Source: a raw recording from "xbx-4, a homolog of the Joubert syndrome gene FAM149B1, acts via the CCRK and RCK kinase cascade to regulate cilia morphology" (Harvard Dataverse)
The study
The authors examine XBX-4, the worm homolog of the Joubert syndrome protein FAM149B1, in sensory cilia of live C. elegans, comparing wild type with mutants of dyf-18, which encodes the worm CCRK kinase. The collection was made to build kymographs and measure particle velocities in AWA, amphid and phasmid cilia. All recordings are deposited, including those filed as not moving or discarded, so movement should not be assumed.

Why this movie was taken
It is one of the dyf-18(ok200) AWA recordings. The head of a live worm is imaged at the cilia of the AWA olfactory neuron. Grey is XBX-4::GFP from a gpa-4-derived AWA promoter (promoter and tag order inferred from the file name); dendrites and tissue autofluorescence may also appear. Single plane, one channel (488 nm), 512 x 512 px, 0.133 µm per pixel; 235 frames, 0.301 s apart, 0 to 70.4 s. No stimulus is recorded; age, immobilisation and orientation are unknown. Light smoothing, fixed contrast with gamma 0.53 (bright spots may clip), no bleach correction. The stack was probably motion-aligned, so shifting black edges, whole-image jumps or rotations can be artefacts.

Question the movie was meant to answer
Where is XBX-4::GFP in AWA cilia of a dyf-18 mutant, and does any of it move along them; if so, in which direction and how fast?

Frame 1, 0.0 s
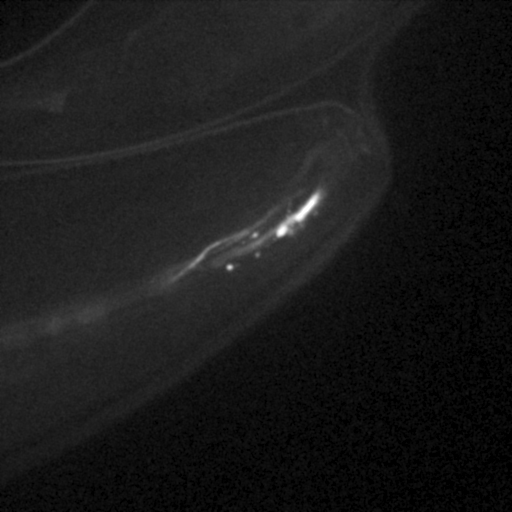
The AWA olfactory neuron sends a dendrite forward to the nose, where it ends in a sensory cilium wrapped by sheath glia; that cilium carries the receptors and channels that detect attractive odours. Cilia make no protein of their own, so intraflagellar transport (IFT) supplies them: kinesin-2 motors carry trains toward the tip and dynein-2 returns them. DYF-18/CCRK activates the MAK-family kinase DYF-5 to restrain cilium length, and losing either elongates worm cilia [PMC9391949]. The experiment asks where the Joubert-linked protein XBX-4 resides when DYF-18 is missing, and whether any of it rides along the cilium.

At the start, XBX-4::GFP is strongly concentrated at the nose end of one dendrite. A compact accumulation, probably the ciliary base or swollen dendritic ending, leads through a dimmer stretch into an intense rod about 5 µm long, probably ciliary; clipping could hide uneven loading inside it. From the rod's tip a very faint loop runs forward and bends back toward a second, parallel process. The loop could be an overlong, thin part of the AWA cilium or a fold of lip tissue; the second process may be the partner AWA. The protein is therefore enriched distally rather than uniformly spread. Small puncta beside the dendrites could be shed vesicles taken up by glia, or autofluorescent granules. A single frame cannot show whether any XBX-4 is moving.

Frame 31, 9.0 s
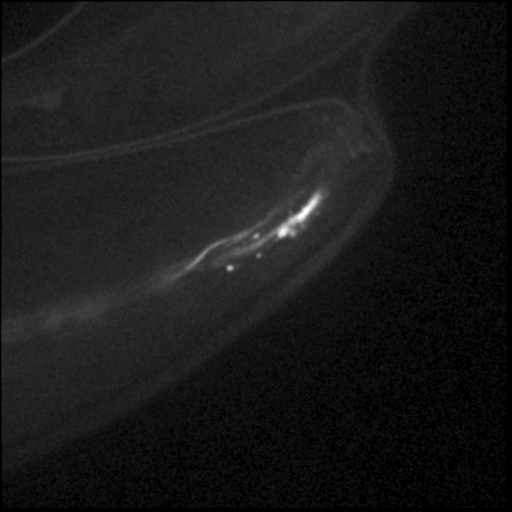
The AWA ending keeps its XBX-4 in the same compartments over these nine seconds: the compact basal accumulation, the dimmer connecting stretch and the rod all stay in place, so most of this pool looks retained rather than in bulk transit. Their brightness changes in opposite directions, however. The basal accumulation dims by about a tenth and the distal rod by about a quarter, while the connecting stretch gains about a seventh and a small lobe beside the base gains more than half. Bleaching dims everything, so it can explain only a small part; a slight tilt that brings the lobe and connecting stretch into focus is likelier, and net export from the rod is not needed.

In this view XBX-4 looks densest in the rod's proximal half and tapers toward the tip, although the same tilt could exaggerate that taper. The lobe could be a side branch of the AWA ending or adjacent vesicles, and better focus could reveal it without any growth.

No discrete particle can be followed along the cilium. Worm IFT typically covers about 0.5 to 1.3 µm/s, so a train would cross the rod within several seconds; faint ones could be lost against its brightness. The puncta beside the dendrites stay put, as expected of stored or glial material rather than motor cargo.

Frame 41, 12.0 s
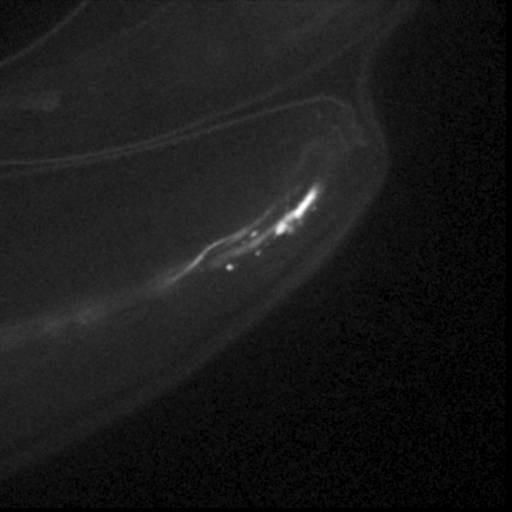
The worm's nose makes a small movement late in this interval, mostly after 11.4 s, and carries the AWA ending with it. The displacement grows toward the nose tip, and the cilium and neighbouring puncta shift together, so this is probably slight head-muscle activity or relaxation of the restrained head, not transport.

XBX-4 stays in the same basal accumulation, connecting stretch and rod. The rod's distal half now looks brighter, by about a fifth, and more evenly filled, while the side lobe and connecting stretch fade. These changes reverse those of the first nine seconds and coincide with the head movement, so they fit the cilium tilting into the focal plane better than XBX-4 being delivered to the tip.

No particle can be followed along the cilium, so a largely retained pool remains the best reading, although faint IFT-borne XBX-4 could be hidden within the rod.

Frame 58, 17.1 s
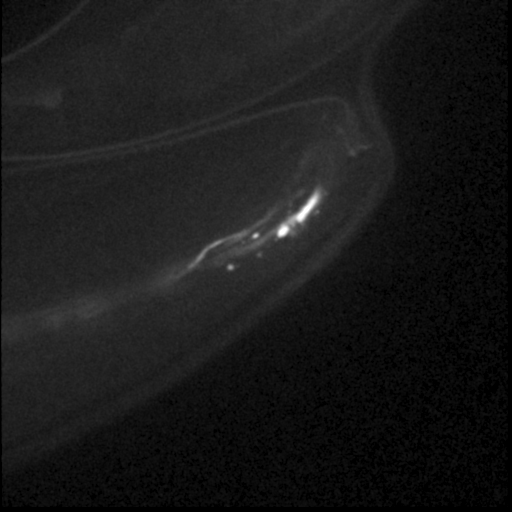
The AWA ending keeps XBX-4 in the same basal accumulation and rod, with their spacing essentially unchanged, while the nose shifts slightly and carries the whole ending with it. Some of that shift may come from image alignment.

The basal accumulation becomes brighter and more compact, most clearly toward 17.1 s, which could suggest XBX-4 returning from the cilium or arriving from the dendrite. However, a separate punctum between the two dendrites brightens as well, while the side lobe, connecting stretch and puncta on the other side fade, and structures at the nose tip look sharper. A slight roll or tilt of the head, bringing structures at different depths into focus, explains this set of changes better than transport. The side lobe's fading therefore need not mean retraction or shedding.

No particle can be followed between base and rod. The bulk pool still looks retained without DYF-18, but without a wild-type comparison that retention cannot be attributed to losing the kinase.

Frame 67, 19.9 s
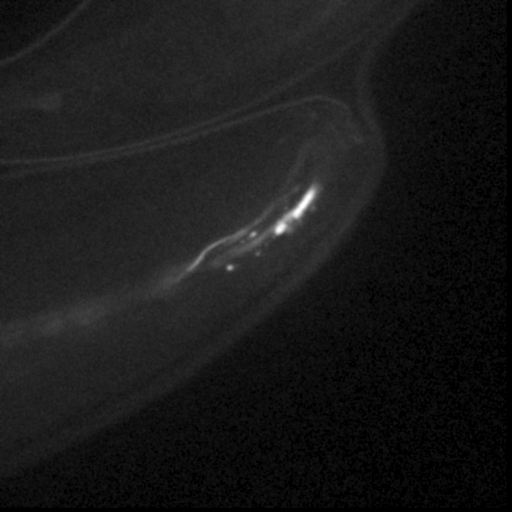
The worm's nose draws back slightly, carrying the AWA ending with it; the displacement is larger at the nose tip than at the cilium and slight at the puncta farther back. A small head-muscle contraction or relaxation in the restrained animal probably causes this, because the basal accumulation and rod keep nearly the same spacing and length.

Some XBX-4 signals reverse their previous changes. The basal accumulation dims by about a tenth and the punctum between the dendrites by about a quarter, while the distal rod brightens by about a fifth and the mouth structures at the nose tip blur. The punctum lies apart from the AWA ending, so its dimming with the base strengthens the tilt or focus explanation and makes the brighter base at 17.1 s poor evidence for XBX-4 arriving there. The side lobe and connecting stretch gain a little from about 18.7 s but slip back by 19.9 s, so the lobe's fate stays open.

No particle can be followed through the connecting stretch into the rod, so no direction or speed can be assigned to XBX-4.

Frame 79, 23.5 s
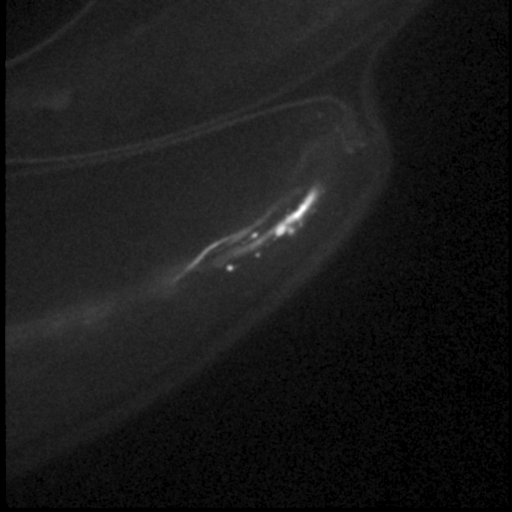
The head moves again, mainly after about 21.7 s, as the mouth structures at the nose tip shift and sharpen; head or pharyngeal muscle probably drives this. With it, the AWA ending shows another depth of its XBX-4 pool: the connecting stretch brightens until it runs almost unbroken into the rod, and the side lobe doubles in brightness and resolves, while the distal rod dims by more than a third and the base by about a fifth.

Taken alone, this could look like XBX-4 leaving the tip for the base, but the base dims as well, and the simultaneous lobe and mouth changes, with the similarity to the tapered rod at 9.0 s, favour tilt. The gap between base and rod was therefore partly a focus effect, not necessarily an XBX-4-poor zone. However, the lobe and mouth now sharpen together, unlike at 17.1 and 19.9 s, so no single tilt explains every change.

The lobe and a fine spur near the rod's proximal end could be branches, since AWA cilia are normally branched. No discrete particle can be followed.

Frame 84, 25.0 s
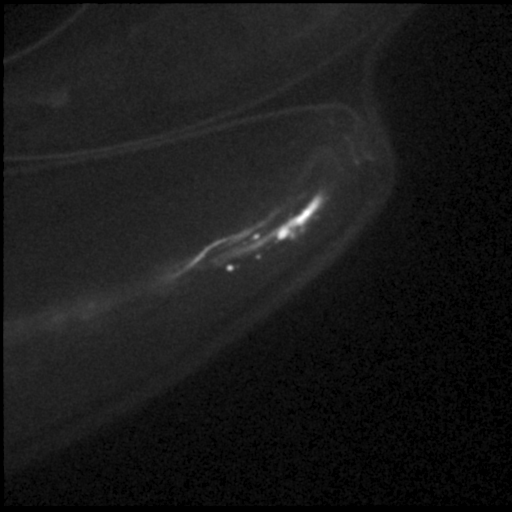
The front of the worm's head bends slightly, swinging the AWA ending with it: mouth structures move most, the cilium less, and the puncta farther back hardly at all. Head muscle is the likely driver. The base-to-rod axis turns by roughly 5 degrees while the spacing between the basal accumulation and the rod's brightest part stays nearly constant, so the ending pivots as a unit. This is tissue movement, not XBX-4 travelling along the cilium.

XBX-4 keeps its distribution, with the connecting stretch still joining base and rod and the proximal rod still brightest. The side lobe and the distal part of the second process fade, and the base looks slightly stronger. Because these changes accompany the bend, a change of depth explains them better than material passing from lobe to base. The mouth stays visible as the lobe fades, again showing that they need not share a focal plane.

No discrete particle can be followed, leaving any faint IFT-borne fraction unresolved.

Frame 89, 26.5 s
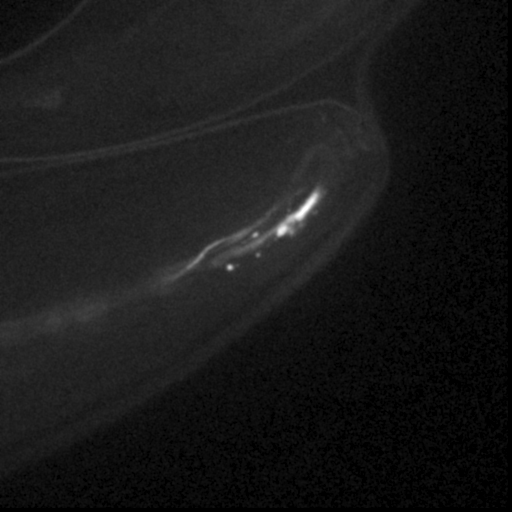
The worm's head now swings back, reversing most of the bend seen at 25.0 s: the nose returns by about 1 µm and the AWA ending rides with it, its base-to-rod axis turning back by about 3 degrees with base-to-tip length essentially unchanged. An elastic return or a relaxing head muscle would do this. With the return, XBX-4 again appears as an evenly filled rod. The distal rod brightens by about two fifths, mostly from about 25.9 s, as its edges sharpen, and the second process becomes traceable farther toward the nose. Since separate structures sharpen together, the cilium settling into focus explains this better than XBX-4 reaching the tip, as at 12.0 s.

The sharper view shows the rod beginning abruptly where the connecting stretch ends. This could mark a real boundary in XBX-4 retention, or a bend between two depths.

Faint spots beside the rod keep their places relative to it, fitting side branches or adjoining vesicles rather than cargo. A typical IFT train would advance about 0.15 to 0.4 µm between consecutive frames; no such stepwise progress is discernible, although the bright rod could mask weak trains.

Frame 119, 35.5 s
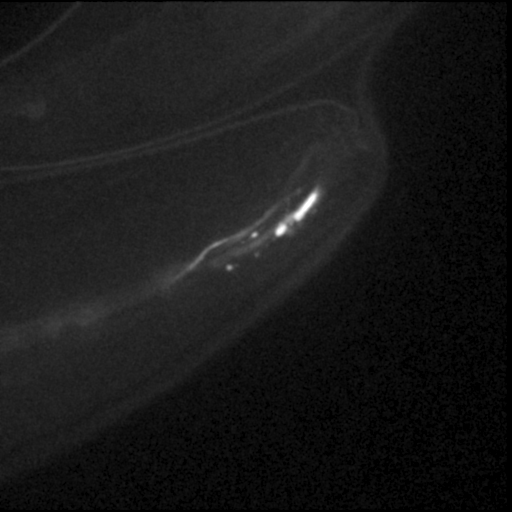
The AWA ending holds XBX-4 in the same base and rod through most of these nine seconds, apart from a slight wobble of the head. Then, between about 34.0 and 35.5 s, the distal rod brightens by nearly half and its edges sharpen, and the basal accumulation becomes about a tenth brighter and more compact. The side lobe, the dendrite just behind the base and the puncta beside it fade, while the second process becomes clearer toward the nose. Unconnected structures changing together fit a small head roll or depth change better than XBX-4 gathering at the base and tip at once. The base-to-rod spacing and rod length hardly change.

The connecting stretch now looks dim while both its neighbours are sharp. It may therefore truly hold less XBX-4, or it may arch out of the focal plane between them; the signal alone cannot identify it as a transition zone. No particle can be followed through it, so retention remains the best reading for the bulk pool.

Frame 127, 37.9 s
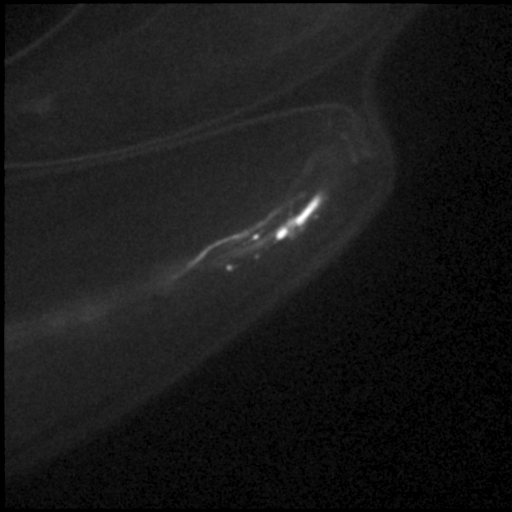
The worm's nose swings slightly again, carrying the AWA ending with it, while XBX-4 stays in the same base and rod. The rod turns by about 3 degrees, and base-to-rod spacing and rod length barely change. The body outline behind the cilium turns the same way, so this is either a rigid head movement or partly image alignment; no cilium remodelling is needed.

From about 36.4 to 37.0 s the mouth structures sharpen, then the rod slims and dims, mostly toward its tip, as the side lobe and a small spot beside the rod become clearer. The spot keeps its place relative to the rod, which fits a branch or adjoining vesicle rather than cargo. A faint strand between the rod's proximal end and the second process could be another fine branch.

The base stays compact and bright as the lobe returns, unlike at 17.1 s, so the two need not exclude each other. A tilt remains the likeliest cause of the tip's dimming, since no particle can be followed leaving it.

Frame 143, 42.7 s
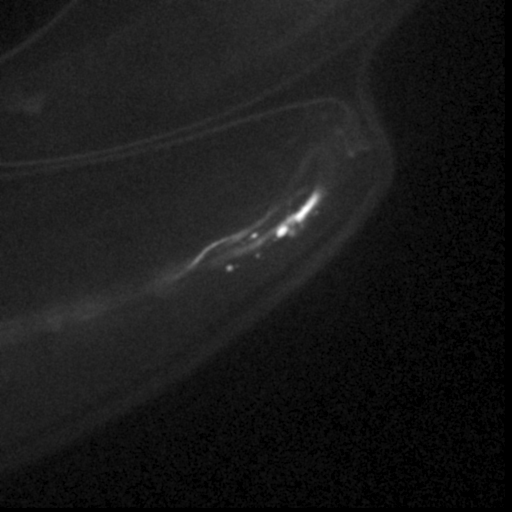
The front of the worm's head keeps shifting, and the mouth structures sharpen mainly between 38.8 and 40.3 s, while the AWA ending holds its XBX-4 in the same base and rod. Base-to-rod spacing and rod length barely change. The rod now curves gently toward its tip, so the cilium probably flexes slightly with the surrounding tissue or shows more of an existing bend.

The connecting stretch and the dendrite behind the base become clearer, and the side lobe rounds up, as the distal rod and the forward part of the second process fade. This again fits a change of depth better than XBX-4 moving out of the tip.

In this view the dendrite appears to pass along one flank of the basal accumulation and into the connecting stretch. The accumulation may therefore be an off-axis swelling or an overlapping structure, making its identification as the ciliary base less certain. No particle can be followed past it or along the rod.

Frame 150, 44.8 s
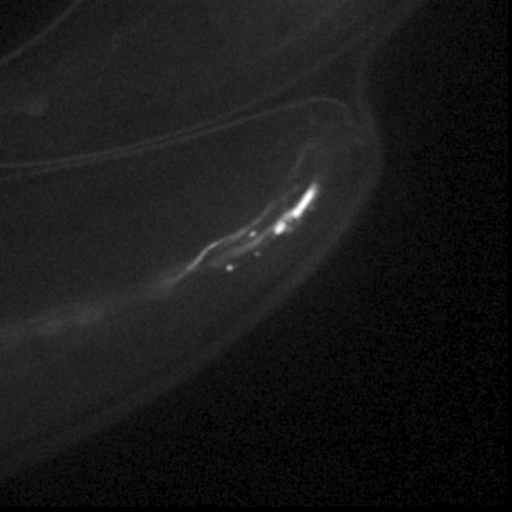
The front of the worm's head draws back and bends a little further, carrying the AWA ending with it: the nose edge moves by roughly 1.3 µm, the cilium less, and the puncta farther back hardly at all. That gradient points to head muscle rather than image alignment alone. The base-to-tip axis turns by about 3 degrees with almost no change in length, so the ending still pivots as a unit.

XBX-4 again fills the rod more evenly, its distal half recovering by about 43.9 s, while the side lobe fades, the base dims slightly and the mouth structures blur. This reverses the change seen at 42.7 s, so the tip's dimming then did not require XBX-4 to leave it; a change of depth remains the likelier cause.

The dendrite still appears to skirt the basal accumulation after this tilt, modestly supporting an off-axis swelling or a separate overlapping structure. No particle can be followed into or along the rod.

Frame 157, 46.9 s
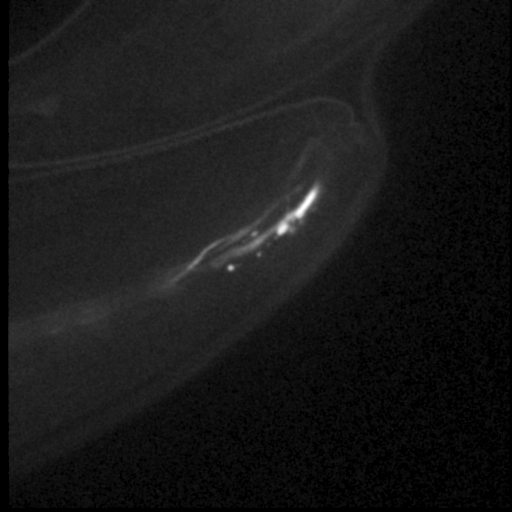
The AWA dendrite becomes clearer just behind the base, and with it the connecting stretch and, more weakly, the side lobe, while the forward part of the second process, the punctum between the dendrites and the distal rod fade. This could suggest XBX-4 arriving along the dendrite, but no front advances along it, and separate structures change in the same seconds. A small tilt that brings this dendrite into focus is likelier, much as at 42.7 s.

Base-to-tip length and axis hardly change, so the AWA ending keeps its shape. Image alignment hides most of this interval's movement: measured against the second body lying alongside, the AWA ending and its puncta slide back by about 1.4 µm, while the nose edge and the tissue farther back move by only about 0.8 to 0.9 µm. The worm is therefore probably pulling its head back, with the internal tissue carrying AWA shifting a little more than the parts on either side.

The clearer dendrite again runs along one flank of the basal accumulation into the connecting stretch, adding some support for an off-axis swelling or overlapping structure. No particle can be followed along this path or in the rod, so the bulk of XBX-4 still looks retained.

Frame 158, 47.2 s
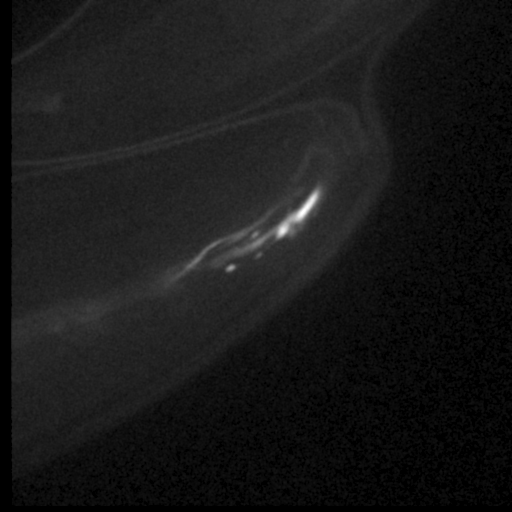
The worm's head jerks back within one 0.3 s step, faster than the bending before, and carries the AWA ending with it. The puncta beside the dendrites and the basal accumulation all stretch along roughly the same diagonal, so the tissue was moving during the exposure. Image alignment hides part of the shift: measured against the second body lying alongside, even the puncta move about 0.5 µm and the rod about 0.7 µm, while that body keeps its place in the field. A bump to the preparation would have moved both, so a brief muscle twitch of the worm itself is likelier.

Relative to the puncta the rod moves by nearly 0.5 µm and the base by less, and the rod looks more curved, so the ending probably flexes slightly as well as shifting. The rod's abrupt proximal boundary softens into the connecting stretch, and the side lobe becomes diffuse. Motion blur explains this better than XBX-4 spilling out of the rod, since unconnected puncta smear too. The displacement is as large as a fast IFT step, so it could mimic transport in a kymograph, but no XBX-4 particle moves relative to the cilium.

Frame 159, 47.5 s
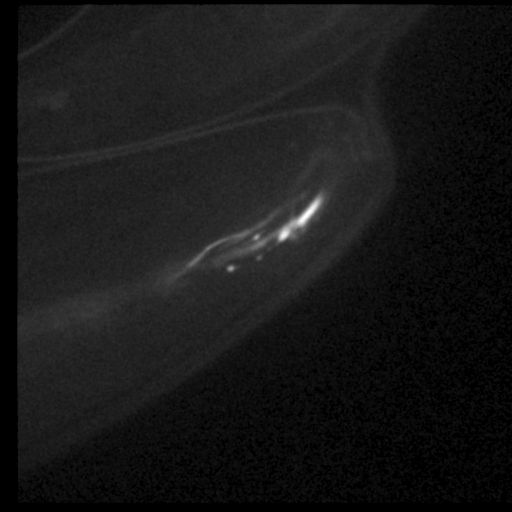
The worm's head keeps pulling back and swinging. Measured against the second body lying alongside, which stays still, the puncta move by about 0.9 µm, the basal accumulation by about 1.1 µm and the rod's tip by about 1.4 µm in this one step, while base-to-tip length stays nearly constant and the axis turns by about 3 degrees. The shift that grows toward the nose shows bending added to a retraction of the whole front, so the worm's own muscle probably drives it.

The smearing at 47.2 s largely clears: the punctum between the dendrites rounds up, the rod regains its abrupt proximal boundary and straightens, and the faint strand between it and the second process reappears. This quick recovery supports motion blur over XBX-4 spilling from the rod, and the extra curvature was either blur or a brief, elastic flex. The side lobe stays diffuse and the mouth structures fade, so depth probably changed too.

XBX-4 remains in the same base and rod, with no particle moving relative to them.

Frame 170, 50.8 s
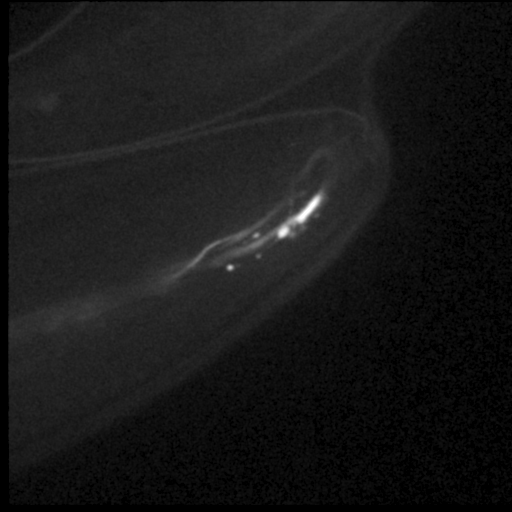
The worm's head finishes its abrupt swing by about 47.9 s and then eases forward again, recovering about 1.6 µm against the second body lying alongside by 50.8 s, as a relaxing muscle would allow. The AWA ending comes to rest with XBX-4 in the same base and rod. The base, side lobe, connecting stretch, dendrite, rod and a small spot beside the rod all sharpen, mainly from about 49.3 s. Such a joint gain fits steadier tissue and better focus rather than XBX-4 arriving, especially as base-to-tip length barely changes. The spot also keeps its place relative to the rod, as a branch or neighbouring vesicle would.

At about 49.1 to 50.5 s the faint loop ahead of the rod comes into its clearest focus. It leaves the rod's tip, reaches about 5.5 µm ahead and bends back toward the forward end of the second process, over 10 µm in all. It is probably a thin, overlong part of the AWA cilium, since another recording of this mutant shows a brighter loop in the same position and cilia lengthen without DYF-18 [PMC9391949]. A lip-tissue fold is less likely. It was already faintly present, so it is not new growth.

The sharper view shows the dendrite passing the rounded basal accumulation on one flank and running into the rod. This strengthens the off-axis swelling or overlapping-structure reading. No particle can be followed along that path.

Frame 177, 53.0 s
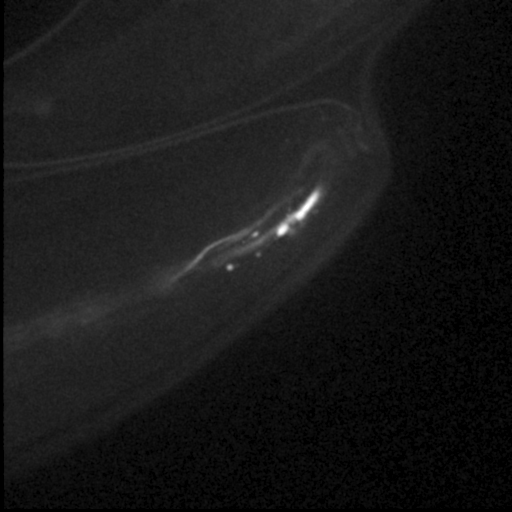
The worm's nose shifts slightly again, and from about 51.7 s the mouth structures sharpen while the loop ahead of the cilium fades back to its earlier faintness. The AWA ending goes with the nose: its base-to-tip axis turns by about 2 degrees and its length barely changes, so head muscle is a likelier cause than cilium remodelling. The loop keeps its course from the rod's tip as it fades, so a change of depth explains its loss better than retraction of a thin cilium.

XBX-4 stays in the same base and rod. The base becomes brighter and more compact while the rod slims and the side lobe and dendrite soften. This could suggest XBX-4 returning from the rod, but a tilt explains the joint changes better.

The dendrite is now harder to separate from the basal accumulation, so the off-axis reading depends partly on viewing angle. A small bump on the connecting stretch lies where the faint strand met it, fitting a fine branch or crossing structure. No particle can be followed from it into the rod.

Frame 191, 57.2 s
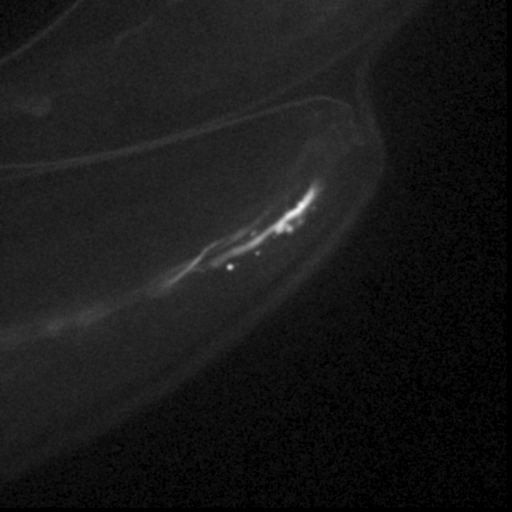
The front of the worm's head draws back slightly and the AWA ending comes to lie at a different depth, showing its XBX-4 as an almost continuous tract from dendrite through connecting stretch into rod. The dendrite starts to strengthen by about 56.6 s, but most of the change comes in the next 0.6 s. About 10 µm of dendrite brightens together with no advancing front, too fast and uniform for motor-driven delivery. The second process and the punctum between the dendrites fade in the same moments, while faint structures well away from the cilium sharpen, so a focal shift is much likelier.

The rod's abrupt proximal edge disappears, so the boundary suggested at 26.5 s was probably largely a depth effect. The dimmer basal accumulation again hangs off the dendrite's flank, beside a now rounded side lobe, supporting an off-axis swelling with branches or adjoining vesicles. A bright nub emerges within the rod; it could be a branch point or overlap, and no travel shows it to be cargo.

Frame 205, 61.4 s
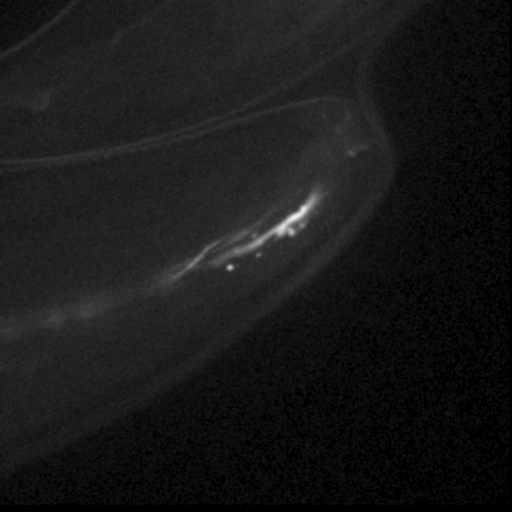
The worm's nose moves forward by about 1 µm, mostly by 59.9 s, undoing the earlier drawing back. The AWA ending shifts only about 0.5 µm, and the puncta behind it shift less. Head muscle relaxing or contracting gently would produce that gradient.

The AWA ending keeps its XBX-4 in a continuous tract from dendrite into rod. The bright nub inside the rod stays about 4 µm from the basal accumulation for these four seconds, and the line joining them turns by only about 2 degrees. A train at worm IFT speeds would have covered roughly 2 to 5 µm, so the nub is probably a branch point, bend or overlap, or stalled material, rather than moving cargo.

Beyond the nub the distal rod dims and blurs while the lobe, the small spot and the mouth structures sharpen, again fitting tilt better than XBX-4 leaving the tip. The lobe now looks more separate from the base, slightly favouring a neighbouring vesicle, although a connecting branch could lie out of focus. No particle can be followed.

